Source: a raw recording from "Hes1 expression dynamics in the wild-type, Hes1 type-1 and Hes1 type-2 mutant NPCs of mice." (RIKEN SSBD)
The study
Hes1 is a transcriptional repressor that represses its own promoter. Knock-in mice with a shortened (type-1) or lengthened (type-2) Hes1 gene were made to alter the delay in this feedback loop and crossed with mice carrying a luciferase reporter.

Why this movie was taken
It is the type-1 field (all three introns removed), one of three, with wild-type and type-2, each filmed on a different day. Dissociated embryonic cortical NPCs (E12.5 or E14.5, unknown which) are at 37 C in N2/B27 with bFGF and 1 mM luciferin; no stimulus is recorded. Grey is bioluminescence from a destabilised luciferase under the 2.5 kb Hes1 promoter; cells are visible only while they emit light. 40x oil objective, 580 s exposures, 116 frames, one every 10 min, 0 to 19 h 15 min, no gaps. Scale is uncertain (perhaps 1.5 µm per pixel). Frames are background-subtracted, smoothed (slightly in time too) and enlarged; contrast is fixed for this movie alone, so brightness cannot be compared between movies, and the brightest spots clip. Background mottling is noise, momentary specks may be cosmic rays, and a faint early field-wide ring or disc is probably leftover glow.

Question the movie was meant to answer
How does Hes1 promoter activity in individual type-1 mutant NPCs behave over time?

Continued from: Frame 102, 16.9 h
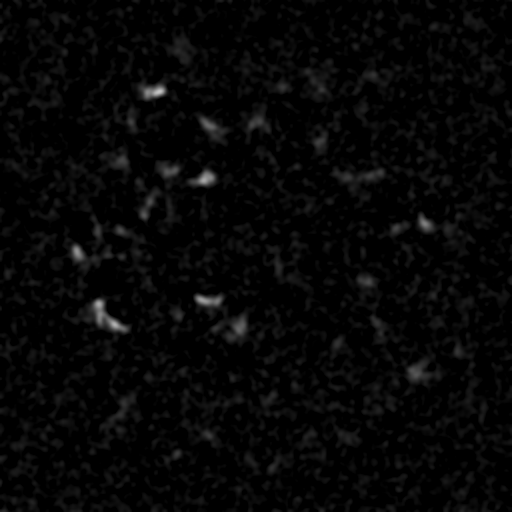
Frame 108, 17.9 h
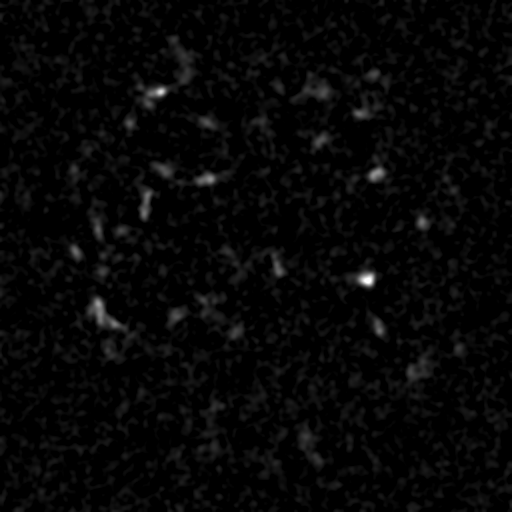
Hes1 promoter activity surges in a progenitor right of centre while the crescent-shaped emitter in the chain below centre shuts down. The rising cell climbs steadily from a faint level at 16.9 h and reaches clipping by about 17.7 h. Release from Hes1 repression or stronger Notch input would fit; its light also becomes more compact, but its total light rises about fivefold, so rounding alone cannot explain the surge. The crescent dims progressively from about 17.2 h and nearly vanishes by 17.9 h, a pulse of roughly an hour and a half.

The two arms of the lower-left emitter part company: the lower one peaks near 17.0-17.1 h and fades, while the upper one peaks about 17.4-17.6 h. They are therefore probably separate cells. The lower arm's two maxima are nearly two hours apart, close to the wild-type cycle, but two peaks without complete shutdown do not establish a rhythm.

At upper right, a horizontal emitter fades by 17.2 h, then a compact source brightens at its right end. The same cell could be re-firing, or a neighbour opening its promoter. Another cell peaks around 17.2-17.4 h and eases, so timing stays cell-specific.

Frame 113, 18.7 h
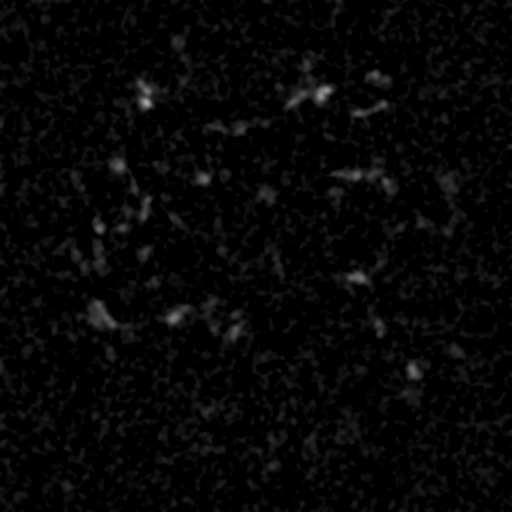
The progenitor right of centre is already closing its Hes1 promoter after the surge: it stays near clipping until about 18.1 h, then dims steadily to moderate by 18.7 h. Its pulse peaked and turned within about two hours, consistent with Hes1 accumulating and repressing. Its light also spreads and shifts slightly, but its total light falls to about a third, so flattening or movement alone would not explain the loss.

At upper right, a diffuse emitter strengthens from about 18.2 h into a compact cell joined to an elongated arm, either one stretched progenitor or two touching cells opening together. Below it, a compact source falls to about a third of its 17.9 h peak by 18.4 h, as a long horizontal emitter begins to build across the same place and is clear by 18.6 h. With no dark gap between them, this is less like Hes1 decay and re-firing than a neighbour switching on or a cell changing shape.

A cell left of the chain below centre and one at lower right also rise, so activity stays asynchronous.

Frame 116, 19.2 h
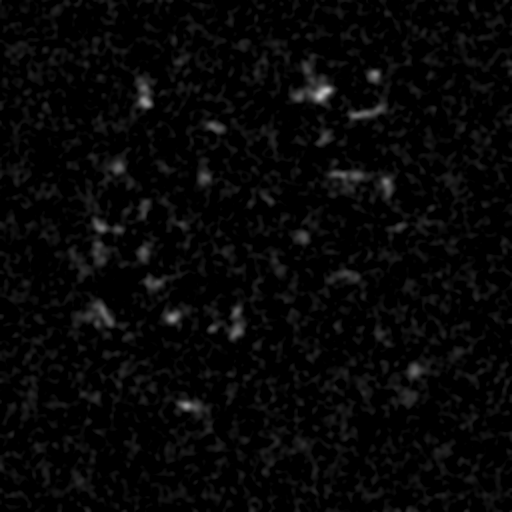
Type-1 progenitors are still opening the Hes1 promoter as the recording ends, so activity has not died out after 19 h. A cell low in the field, previously at noise, is faint at 18.9 h and clearly on by 19.1-19.2 h, and weaker emitters appear near the centre and below the upper-right pair. The cell right of centre completes its fall to a faint arc, consistent with continuing Hes1 repression, though its spread shape leaves defocus possible.

At upper right, the compact cell keeps brightening while the arm beside it loses its far end. Separate cells or a retracting process would both explain this.

Across the movie, losing the introns did not lock these cells at one level. They pulse asynchronously, from about an hour to nearly eleven hours on, and at least four cells rose three or four times in place, at uneven intervals of roughly 1-2.5 h and mostly without going dark. That fits feedback with weakened timing plus transcriptional noise, but the wild-type field filmed the same way is about as irregular, with similar spacing between maxima. Irregularity alone therefore cannot be pinned on the shortened delay.

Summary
Hes1 represses its own promoter until its mRNA and protein decay and the promoter reopens. Removing the introns should bring repression sooner and, in theory, weaken oscillation. The unstable luciferase reports net promoter activity, Notch drive minus Hes1 repression, in each visible progenitor.

Activity began very unevenly at 0 h, and by 0.7 h neighbouring cells were moving in opposite directions. A complete pulse of about an hour had appeared by 2.3 h. Other cells stayed on for hours: the central cell faded in place to near silence by about 6.2 h, an upper-left cell shut abruptly at 8.5-9.0 h, the chain cell below centre surged at about 11 h and tapered until about 15.4 h, and one upper-central cell stayed on for nearly 11 h, from 4 h until it shut at 14.7-15.0 h. Several cells rose repeatedly in place, and the cell right of centre pulsed between 17 and 19 h. New cells were still switching on at 19.2 h, so the culture remained active. Simultaneous rises and falls argue against dish-wide causes for individual changes.

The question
The movie answers partly. Promoter activity in type-1 progenitors is dynamic and asynchronous, with active phases from about an hour to many hours. Clear single pulses appear at 0.7-1.8, 5.9-7.5 and 17-19 h. The best repeats in one place are a cell just below centre (2.9, 4.3, 5.7 h), an upper-right cell (4.0, 5.2, 6.0, 7.4 h), a left-central cell (7.4, 9.5, 11.0 h) and an upper-left cell (10.2, 12.7, 14.1, 16.0 h). Their intervals run from about 0.8 to 2.5 h, mostly without full shutdown, so none is a sustained regular rhythm. In cells followed for at least four or five hours, the median spacing between successive maxima was about 2.1-2.5 h here and 2.3-2.7 h in the wild-type field, with large spread in both (about half the mean); an artificial 2.3 h rhythm added to this movie was recovered with almost no spread. These simple measures do not separate the genotypes, and there is one field of each. A review reports that shortened or lengthened alleles abolish Hes1 oscillation in progenitors (PMC12546922); this field neither confirms nor refutes that. Clipping, movement, focus and invisible silent cells limit tracking. Damping needs more cells, verified identities and spectral analysis.

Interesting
1. Neighbours sometimes opposed each other (4.4 h; swapping back at 13.9 h) but sometimes were active together (5.0 h, upper-central pair at 5.9 h). Notch coupling, shared ancestry or chance could explain this; related HES5 forms small clusters of similar cells in spinal cord (PMC8144840). Confidence is low. Test by comparing neighbour correlations with shuffled pairs, with and without a gamma-secretase inhibitor, while marking membranes and lineage.

2. Compact, rounder signal accompanied three apparent surges, but not in the same way. At 8.2-8.4 h total light hardly changed, so the cell mainly rounded or refocused; at 11.0 h it more than doubled and at 17.7 h it rose about fivefold, so output itself increased. Promoter activity might vary with cell shape or cell cycle. Test with a constitutive luciferase, a cell-cycle reporter and integrated light per cell.

3. Shutdown was abrupt in two long-active cells (8.5-9.0 h, 14.7-15.0 h), with light halving about every 10 min, but took an hour or more in others (6.2-7.5 h, 14.1-15.4 h). The fast cases show the luciferase can clear that quickly if the cells stayed healthy and in focus, so slow declines probably reflect tapering transcription. Death or defocus could mimic the abrupt cases. Confidence is low to moderate. Test with live nascent-transcript imaging, a viability marker and a measured luciferase half-life.

